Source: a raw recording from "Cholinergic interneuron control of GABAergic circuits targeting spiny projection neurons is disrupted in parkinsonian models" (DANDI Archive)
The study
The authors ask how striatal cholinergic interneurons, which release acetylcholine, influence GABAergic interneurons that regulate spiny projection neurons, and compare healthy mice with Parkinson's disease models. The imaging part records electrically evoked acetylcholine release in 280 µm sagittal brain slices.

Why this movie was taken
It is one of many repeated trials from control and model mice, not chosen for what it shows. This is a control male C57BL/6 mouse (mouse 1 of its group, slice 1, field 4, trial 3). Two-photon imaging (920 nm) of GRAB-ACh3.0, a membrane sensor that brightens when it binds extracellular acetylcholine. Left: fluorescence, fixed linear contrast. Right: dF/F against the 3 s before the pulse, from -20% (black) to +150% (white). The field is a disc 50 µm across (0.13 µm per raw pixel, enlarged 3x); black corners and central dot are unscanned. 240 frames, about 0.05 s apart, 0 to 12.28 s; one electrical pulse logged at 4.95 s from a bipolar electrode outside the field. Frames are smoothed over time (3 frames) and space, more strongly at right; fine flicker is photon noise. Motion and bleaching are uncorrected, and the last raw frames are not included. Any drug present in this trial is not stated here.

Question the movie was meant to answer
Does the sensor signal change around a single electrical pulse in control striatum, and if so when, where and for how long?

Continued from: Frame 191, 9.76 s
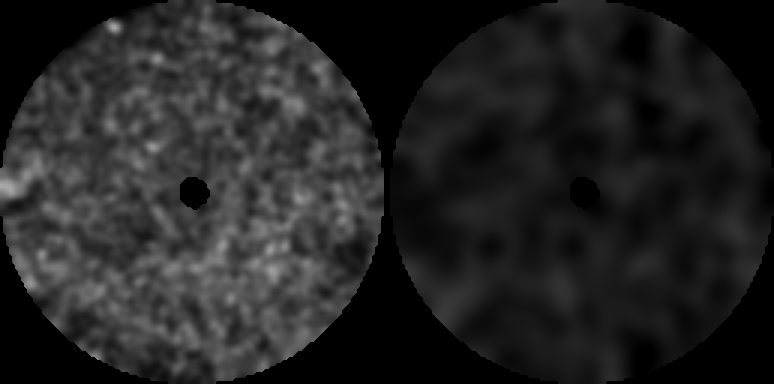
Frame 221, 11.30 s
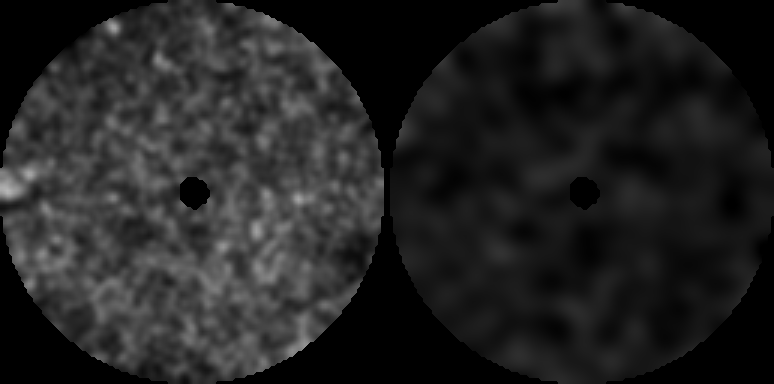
The striatal neuropil remains at rest about 4.8 to 6.3 s after the pulse, with no second acetylcholine release. GRAB-ACh3.0 shows only passing patches, such as one above the centre at 10.02 s and an arc nearer the rim at 11.05 s. Each is gone by the next sample, 0.25 s later, without spreading, so photon noise explains them best.

The average dF/F still sits about 5-6% below zero, with no clear recovery. The bright edge process, which barely responded to the pulse, sags by a similar amount. A cholinergic interneuron pause after the volley would probably have ended by now, so bleaching or slow drift is the likelier cause, although slightly lower tonic acetylcholine remains possible.

The bright edge process alternates between sharp and soft while staying in place, as small focus changes or noise would produce. Near it, a faint ring about 5 µm across is easier to see from 10.53 s, although it was already present before the pulse. It may be membrane around a small cellular profile, but it has no matching dF/F signal.

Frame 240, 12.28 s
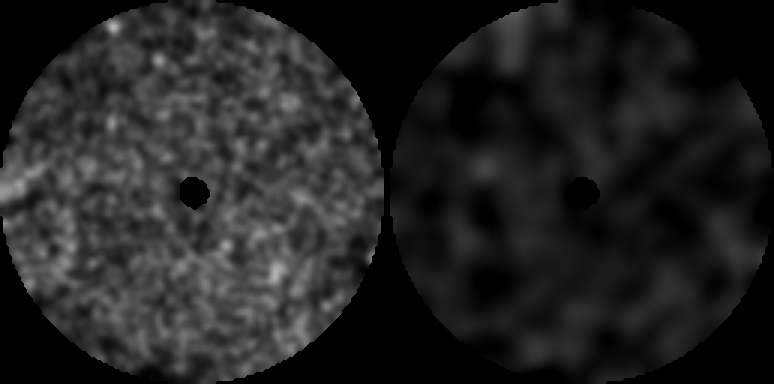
The striatal neuropil stays at rest to the end, about 7.3 s after the pulse, with no second acetylcholine release. GRAB-ACh3.0 patches still change place without spreading. They look stronger in the last frame, reaching about 20-30% dF/F near the upper rim, but dark patches deepen too, so noise, perhaps less averaged at the end of the smoothing, is likelier than release. The average remains about 6% below zero, which still fits mild bleaching, since the barely responsive edge process sags equally.

The bright edge process, the dark gap and the faint ring near the process persist, so the tissue has stayed nearly in place.

In this trial, one pulse thus evoked one field-wide acetylcholine transient: it peaked at a field average near 75% dF/F within about 0.1 s, halved about 0.25 s later, and had nearly faded by about 1.7 s, last below the centre. Synchronous release followed by diffusion, hydrolysis and sensor unbinding explains this best, although a slight tissue shift may have added to the late tail. Tonic acetylcholine and autoreceptor braking remain untested here.

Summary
Striatal cholinergic interneurons reach nearly all of the neuropil through dense axons, so a pulse that excites many of these axons together can flood a small region with acetylcholine. Diffusion and acetylcholinesterase then remove it, while GRAB-ACh3.0 smears the rise and fall. Through 4.83 s the tissue rested, with only noise-like flicker on a baseline that first sank about 10%, probably by bleaching; any tonic acetylcholine was hidden in that baseline.

Around the pulse, sensor binding rose from 4.88 s, covered nearly the whole field by 4.98 s and peaked at a field average near 75% dF/F at about 5.04 s. It had halved by about 5.29 s, slowed into a tail that lasted longest below the centre, and was near baseline by 6.68 s. No second release followed through 12.28 s. A late sag to about -6% fits bleaching, because the barely responsive edge process sagged as much. Synchronous release, clearance and sensor unbinding explain this best, although the movie shows only the sensor's signal and neither enzyme activity nor firing. In other striatal slices, an acetylcholinesterase-inhibiting drug prolongs this sensor's decay (PMC13449880).

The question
Yes: the sensor signal changes, and the movie answers clearly for this trial. The frames from 4.88 to 5.04 s show the rise, 5.09 to 5.45 s the main fall, and 5.60 to 6.68 s the tail. The response covers almost the whole 50 µm disc, except for the bright edge process and, largely, the dark gap. It peaks within about 0.1 s of the pulse, halves in another 0.25 s and has nearly faded by about 1.7 s, with a trace of 2-3% below the centre until about 8 s.

Exact onset is only partly answered, because temporal smoothing blurs it. The centre-before-rim order is probably scan timing, since other control fields show it too; centre and rim then fall together. One trial without a drug or no-pulse control cannot prove the transmitter source or typical behaviour.

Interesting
1. The neuropil below the centre kept its signal longest, averaging about 33% dF/F at 5.45 s against 19% in the upper half, and took about 0.35 s after the peak to halve against 0.2 s. Photon noise is excluded for so broad and lasting a difference, and three other control fields show no such zone. Acetylcholinesterase could be sparser there, or release more prolonged. Confidence is low to moderate, because the edge process dimmed by about 10% from 5.55 to 6.6 s, suggesting a slight tissue shift during the tail. Test: see whether the zone recurs across motion-corrected trials, whether an esterase inhibitor removes the difference, and stain the same field for the enzyme.

2. The bright edge process barely responded, at most about 5-10%, while its neighbours brightened. Its fluorescence may come from intracellular sensor or autofluorescence. I am fairly sure of the weak response, but not of the cause. Test: apply saturating acetylcholine, image an unlabelled slice, and co-label cell types.

3. No broad undershoot followed the transient, although cholinergic interneurons can pause after a volley. Either no strong pause occurred, or tonic acetylcholine contributes little to the baseline. Confidence is low because sensor unbinding, noise and bleaching could hide one. Test: record their firing during imaging, and measure the baseline drop with a muscarinic antagonist that blocks the sensor.

